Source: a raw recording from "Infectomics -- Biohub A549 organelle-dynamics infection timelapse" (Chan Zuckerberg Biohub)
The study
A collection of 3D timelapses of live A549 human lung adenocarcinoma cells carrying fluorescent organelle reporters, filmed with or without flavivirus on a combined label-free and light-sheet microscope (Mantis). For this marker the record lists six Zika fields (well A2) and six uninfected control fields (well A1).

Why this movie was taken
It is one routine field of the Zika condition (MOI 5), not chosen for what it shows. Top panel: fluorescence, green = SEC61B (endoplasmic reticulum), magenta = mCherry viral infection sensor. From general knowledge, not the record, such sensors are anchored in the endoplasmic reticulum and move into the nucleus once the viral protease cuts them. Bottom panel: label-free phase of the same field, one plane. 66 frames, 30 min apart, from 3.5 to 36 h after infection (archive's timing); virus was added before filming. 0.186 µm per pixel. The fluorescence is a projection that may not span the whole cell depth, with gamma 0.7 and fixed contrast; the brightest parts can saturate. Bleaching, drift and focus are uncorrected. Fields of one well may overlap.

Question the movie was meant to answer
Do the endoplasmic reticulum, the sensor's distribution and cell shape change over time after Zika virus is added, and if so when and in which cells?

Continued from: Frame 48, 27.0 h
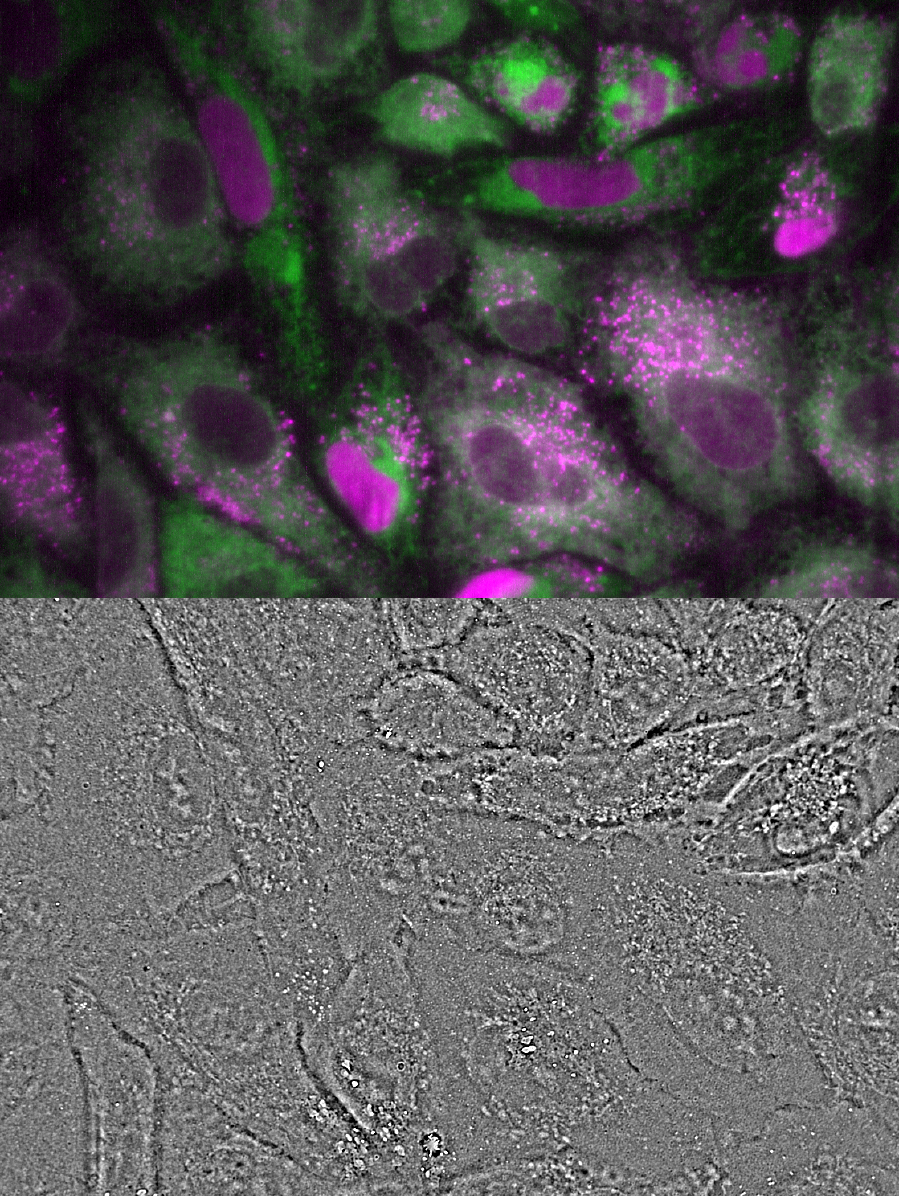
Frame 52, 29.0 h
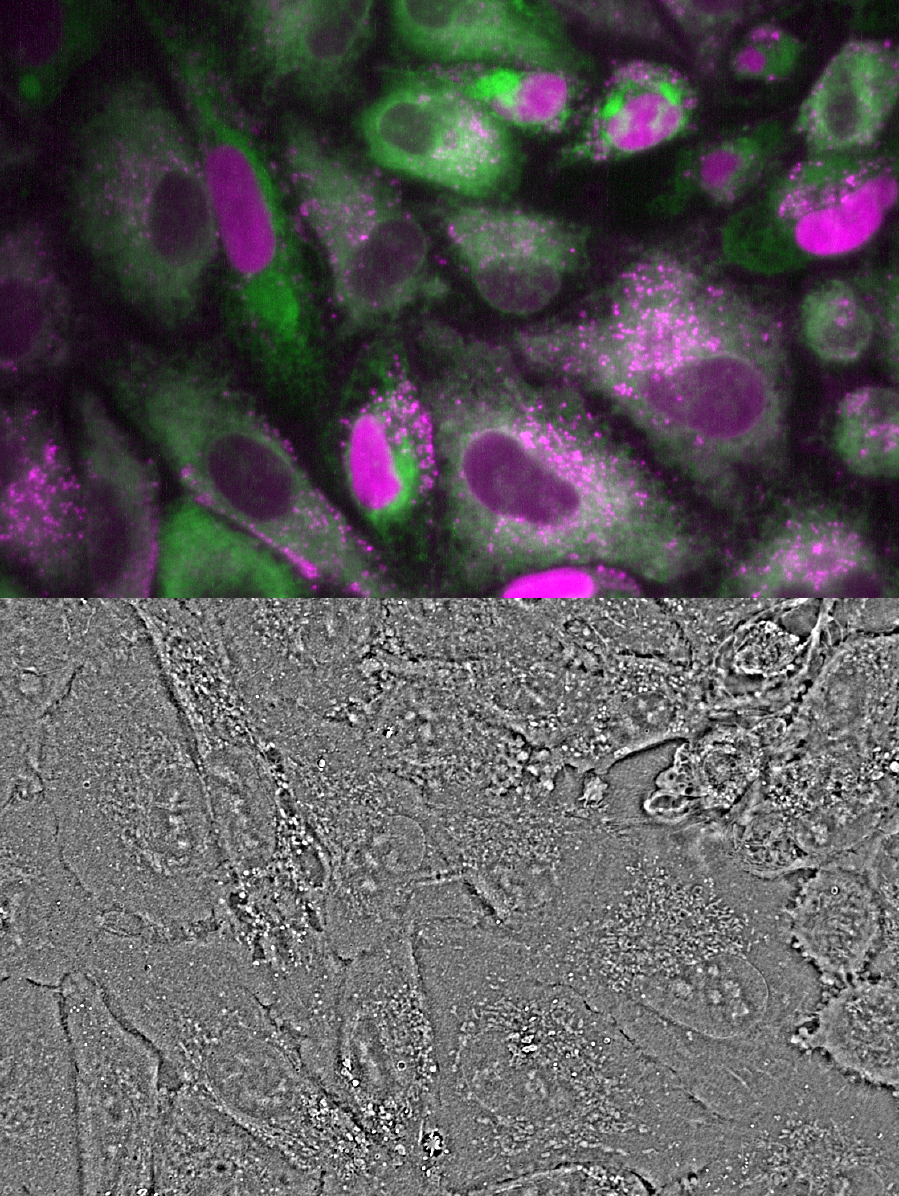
Two sensor-positive cells break down while others load their nuclei further. The bipolar cell collapses abruptly: it is still elongated at 28.5 h, but by 29.0 h it has vacated its place, and a small body with a condensed sensor-positive nucleus lies at its former right end, beside phase-contrasting blebs. The third compact cell at the upper edge rounds from 28.0 h, and its nucleus condenses from roughly 90 to 20 µm² by 29.0 h. Death, probably apoptosis-like, fits both. Mitosis fits poorly because the sensor stays nuclear, though detachment remains possible.

In the elongating cell, nuclear mCherry rises by about three-quarters from 27.0 to 29.0 h, after its ER ball appeared and while it remains long, so compaction is a poor explanation. The two compact sisters also brighten, while the far-left cell's nucleus stays dim. This fits renewed or late protease activity.

Sensor-poor cells keep proliferating: one at the right border rounds around an ER-free bar at 28.5 h, then forms two daughters by 29.0 h. The ER-bright upper-edge cell re-spreads with a dim nucleus, supporting its suspected division. The intense right-hand cell's nucleus broadens by 28.0 h and its body flattens, so its earlier shrinkage was reversible. The left daughter's puncta clear its nucleus, exposing its kidney shape.

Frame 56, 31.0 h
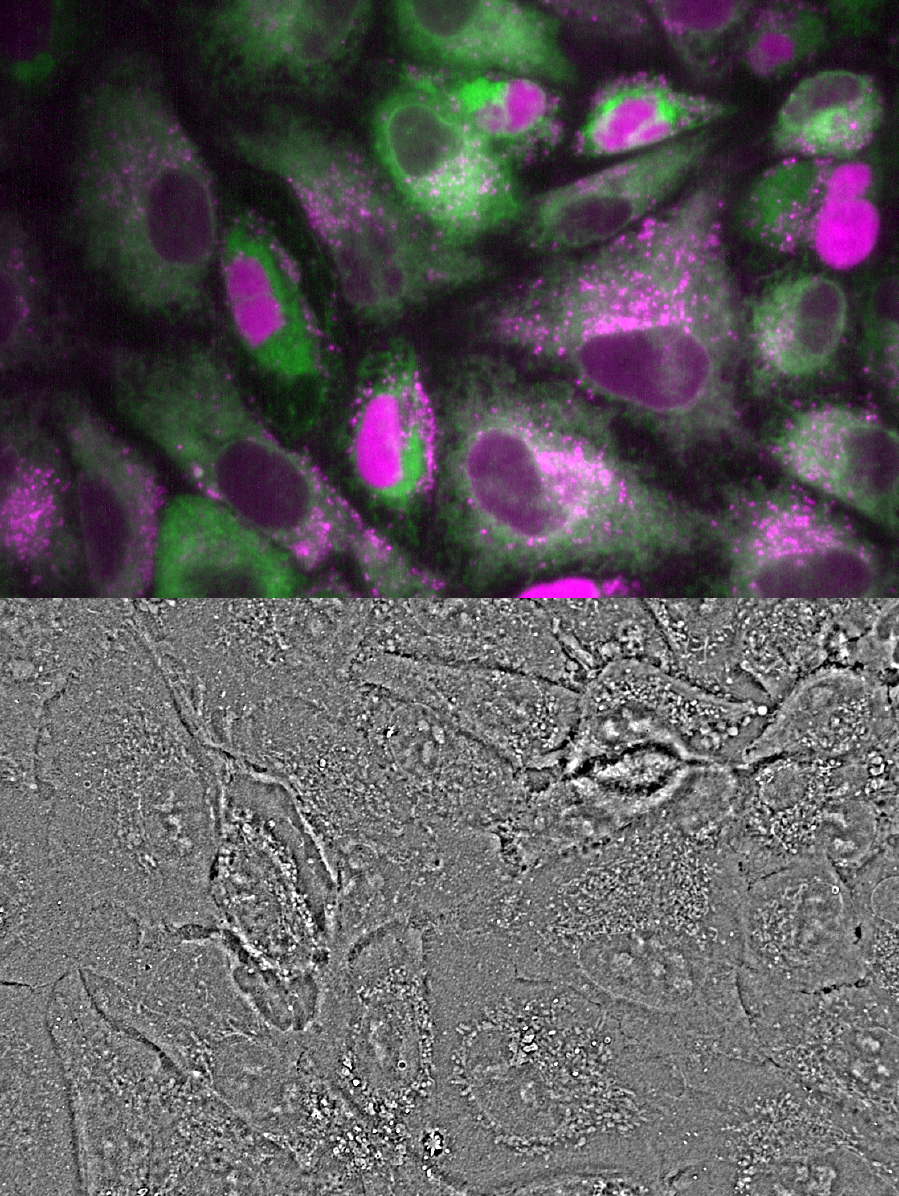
The elongating sensor-positive cell beside the far-left cell contracts. From 29.5 h it pulls in its long processes, and by 31.0 h it is a short body with sharp phase-contrast margins, ER along one side and a smaller, uneven nucleus. Its nuclear mCherry climbs further, partly because the smaller nucleus concentrates it, and staying nuclear argues against open mitosis; early injury or loss of adhesion is possible, but the right-hand cell's earlier recovery advises caution.

That right-hand cell's nucleus constricts progressively into two abutting lobes by 31.0 h beside a compact ER mass. The intact sensor signal suggests nuclear deformation, not cytokinesis, perhaps from perinuclear membrane or cytoskeletal pressure.

The third compact cell at the upper edge stays a small body with a condensed nucleus and does not re-spread, which favours death over transient rounding. The collapsed bipolar cell's condensed nucleus is no longer recognisable by 29.5 h, so the remnant probably detached or broke up; a sensor-poor neighbour stretches toward the vacated area. The two daughters at the right border re-spread with SEC61B rims and dim nuclei, so cells with little cleaved sensor still complete division normally.

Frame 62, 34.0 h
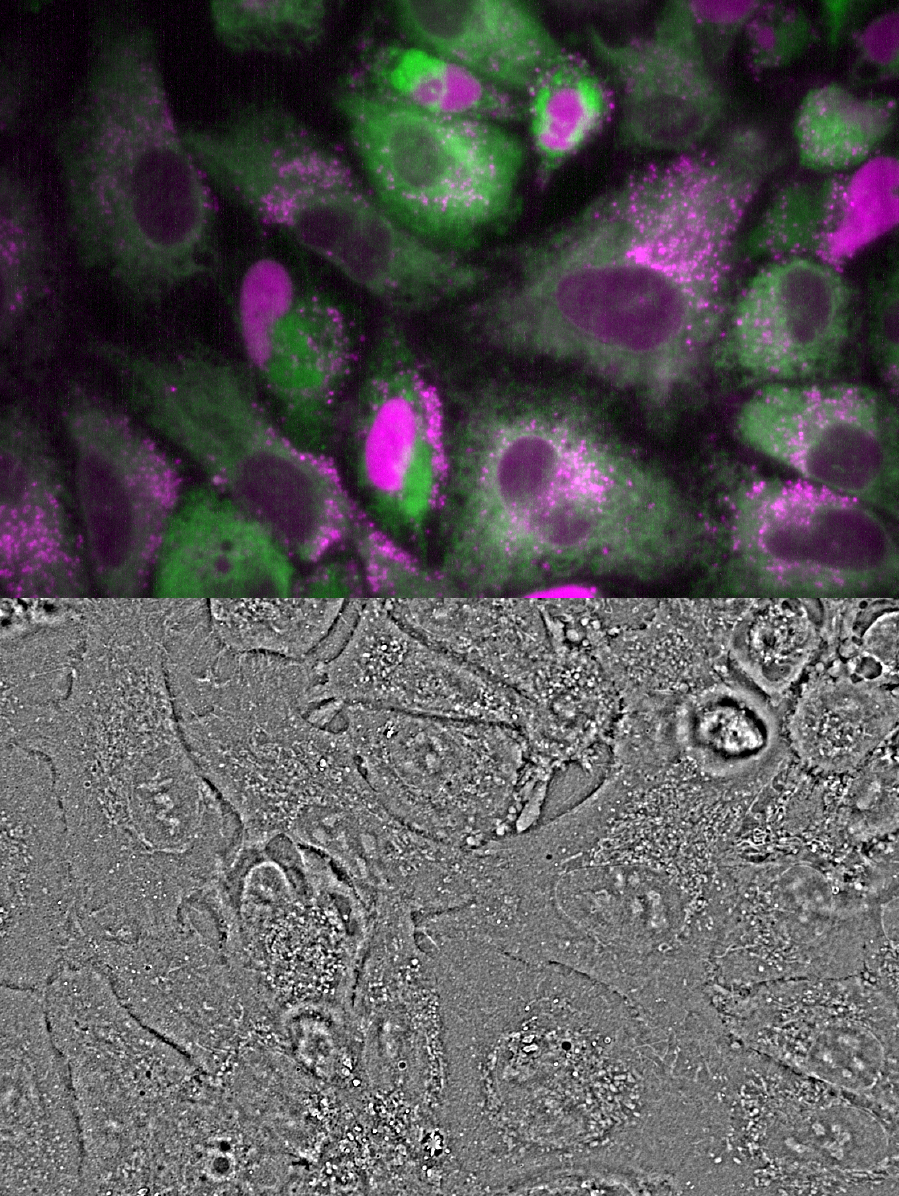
The elongating sensor-positive cell survives its contraction but reorganises its interior. By 32.5 h its sharp phase-contrast margins soften, and nuclear mCherry appears weaker as SEC61B-marked ER lies over the nucleus. From 33.0 h an elongated nucleus emerges at one side of a round, granular ER mass, with sensor still inside and as bright again by 33.5 h as at 30.5 h. Overlap or focus could explain the dip. Loss of adhesion or reversible contraction now fits better than collapse, but the one-sided ER mass remains what Zika replication would produce.

The right-hand cell's two nuclear lobes merge into one elongated body by about 33.0 h, confirming deformation rather than division. The second compact cell at the upper edge, sister of the leftmost, withdraws its tapered end and rounds, with ER around its notched, intensely sensor-positive nucleus. The third stays shrunken, its small nucleus fading.

Nuclear lobing also returns in the large spread cell's left daughter: its nucleus narrows from 32.5 h, leaving two apparent bodies around the puncta by 34.0 h. Its earlier reversible lobing, without a sensor rise, argues that nuclear shape alone is a poor infection marker; a cell with two nuclear bodies around its puncta is present in an uninfected field too.

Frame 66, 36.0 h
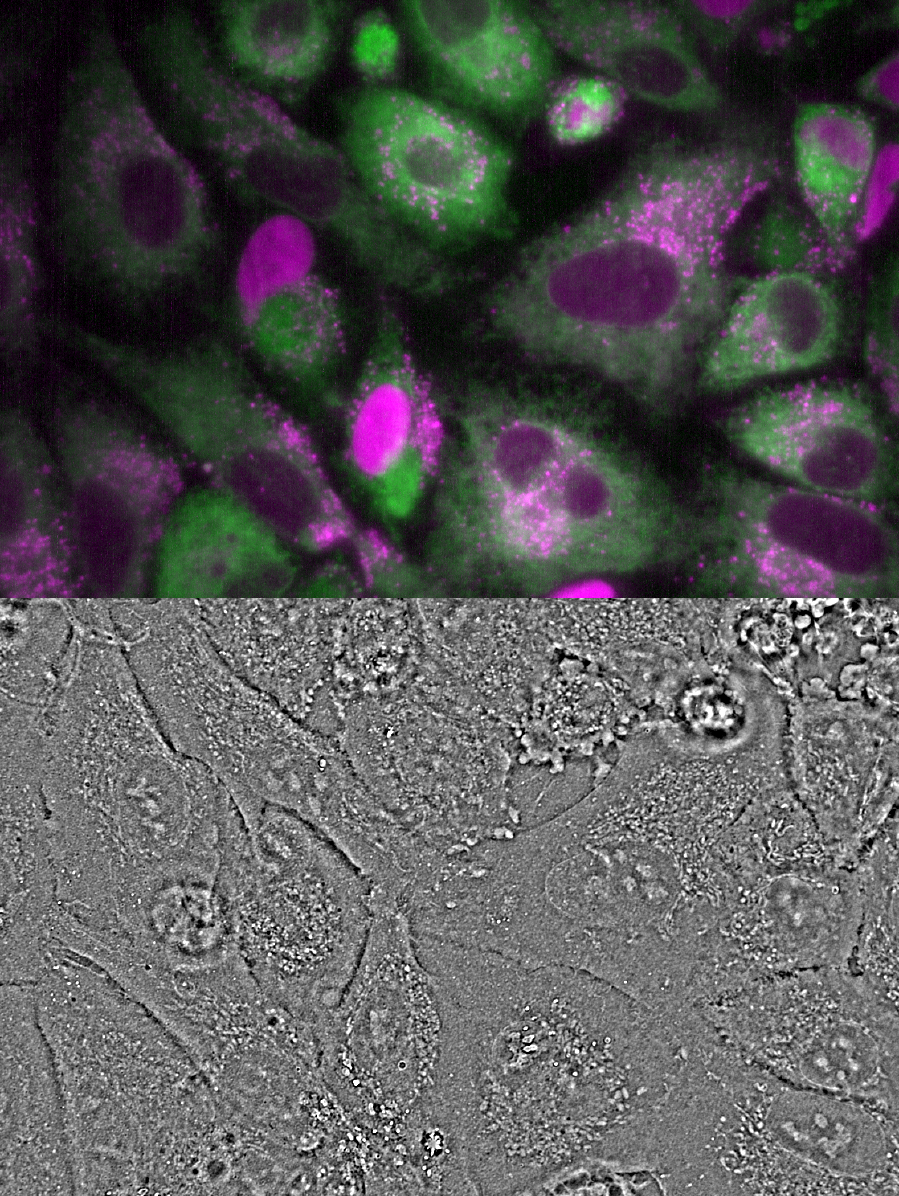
The two compact sisters at the upper edge break down, adding to the bipolar and third compact cells' earlier collapse. The leftmost keeps its ER mass and nuclear mCherry through 35.0 h, but by 35.5 h only a small, round SEC61B-bright body remains, without a recognisable nucleus. Its sister stays compact with a bright nucleus until 35.5 h, then becomes a speckled remnant with its mCherry broken up, beside blebbing phase margins. Death, probably apoptosis-like, fits both, although detachment could contribute. Collapse after many hours of nuclear sensor and juxtanuclear ER fits late Zika damage.

This outcome is not uniform. The lower-border cell keeps its intense nucleus and ER mass. The elongating cell stays attached and its nucleus smooths, but it remains sensor-rich and cups a round ER mass, so it has survived rather than reverted. Farther right, a compact ER-rich cell, probably the formerly sensor-poor spindle-shaped one, re-spreads with an ER mass beside a nucleus whose sensor rises from 34 to 36 h; this may be a late-appearing infection. Most other nuclei remain dim. The large spread cell's left daughter keeps two nuclear lobes, which swing round with their puncta without gaining sensor. Uninfected fields show no sensor-bright nucleus paired with an ER mass at this age, so infection probably became evident in a subset.

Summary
Zika translates and replicates its genome on the ER, so SEC61B shows the membrane it would use, while nuclear mCherry should report viral protease. At 3.5 h most cells had reticular ER, sensor puncta and dim nuclei; a few already held nuclear sensor, probably from leakage. The cells kept migrating and dividing, and by 16 h they had closed the gap. After divisions at 9.5 and 11 h, two sensor-holding cells' daughters refilled their nuclei, as expected for re-import of mCherry already freed.

From about 13-16 h, a subset of nuclei gained sensor without dividing again, and most of these rose steadily to 22 h, when several also gathered ER beside deformed nuclei. The elongating cell lagged: its ER mass appeared by 27 h and its main sensor rise came at 27-31 h. The bipolar and third upper-edge cells collapsed at 28-29 h and the two compact sisters at 35.5-36 h, probably by dying. Other sensor-positive cells survived, and most cells stayed dim and spread.

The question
Yes, in a subset of cells. The gap's upper daughter and the compact cells at the upper edge and lower border gain nuclear sensor first, from about 13-16 h, with the bipolar cell close behind. By 22-27 h, the upper-edge compact cells and the compact lower-border cell combine bright nuclei with ER masses, and the bipolar cell has ER caps. Collapse follows at 28-29 h and 35.5-36 h. Neighbours' dim nuclei argue against focus. Three uninfected fields show puncta, faint nuclear sensor and an occasional shrunken cell, but no sensor-bright nucleus paired with an ER mass; a second Zika field shows many. Leakage alone is therefore unlikely, and the order fits infection, protease activity, then damage. Viral protein is not seen, fields of one well are not independent, and compaction or detachment could contribute. Dim cells may be uninfected, late or poor reporters.

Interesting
1. Sensor-poor cells divided through 29 h, whereas no strongly sensor-positive cell was seen dividing after 22 h. The compact sisters and the gap's daughter had divided at 9.5-11 h, before their sensor rose. Infection may slow the cycle, or non-dividing cells may accumulate more sensor. Confidence is low to moderate, as few cells were followed. Track lineages in both wells with a cell-cycle reporter, then stain for viral protein.

2. The ER mass sat in a nuclear concavity in several sensor-positive cells. In other work, Zika replication vesicles and remodelled ER gather on one side of the nucleus at the microtubule-organising centre of A549 cells, and depolymerising microtubules prevents this (PMC13288479). The association here is clear; that the mass is such a cluster is likely but untested. Stain for double-stranded RNA, NS3 and vimentin, and use correlative electron microscopy.

3. The large spread cell's left daughter repeatedly lobed and turned its nucleus together with its puncta, without a sustained sensor rise. An uninfected field also holds a cell with two nuclear bodies around its puncta, so this needs no virus. Centrosome-linked motors probably couple them. The movement is clear, the mechanism a guess. Label centrosomes and lysosomes, and inhibit dynein in uninfected cells.

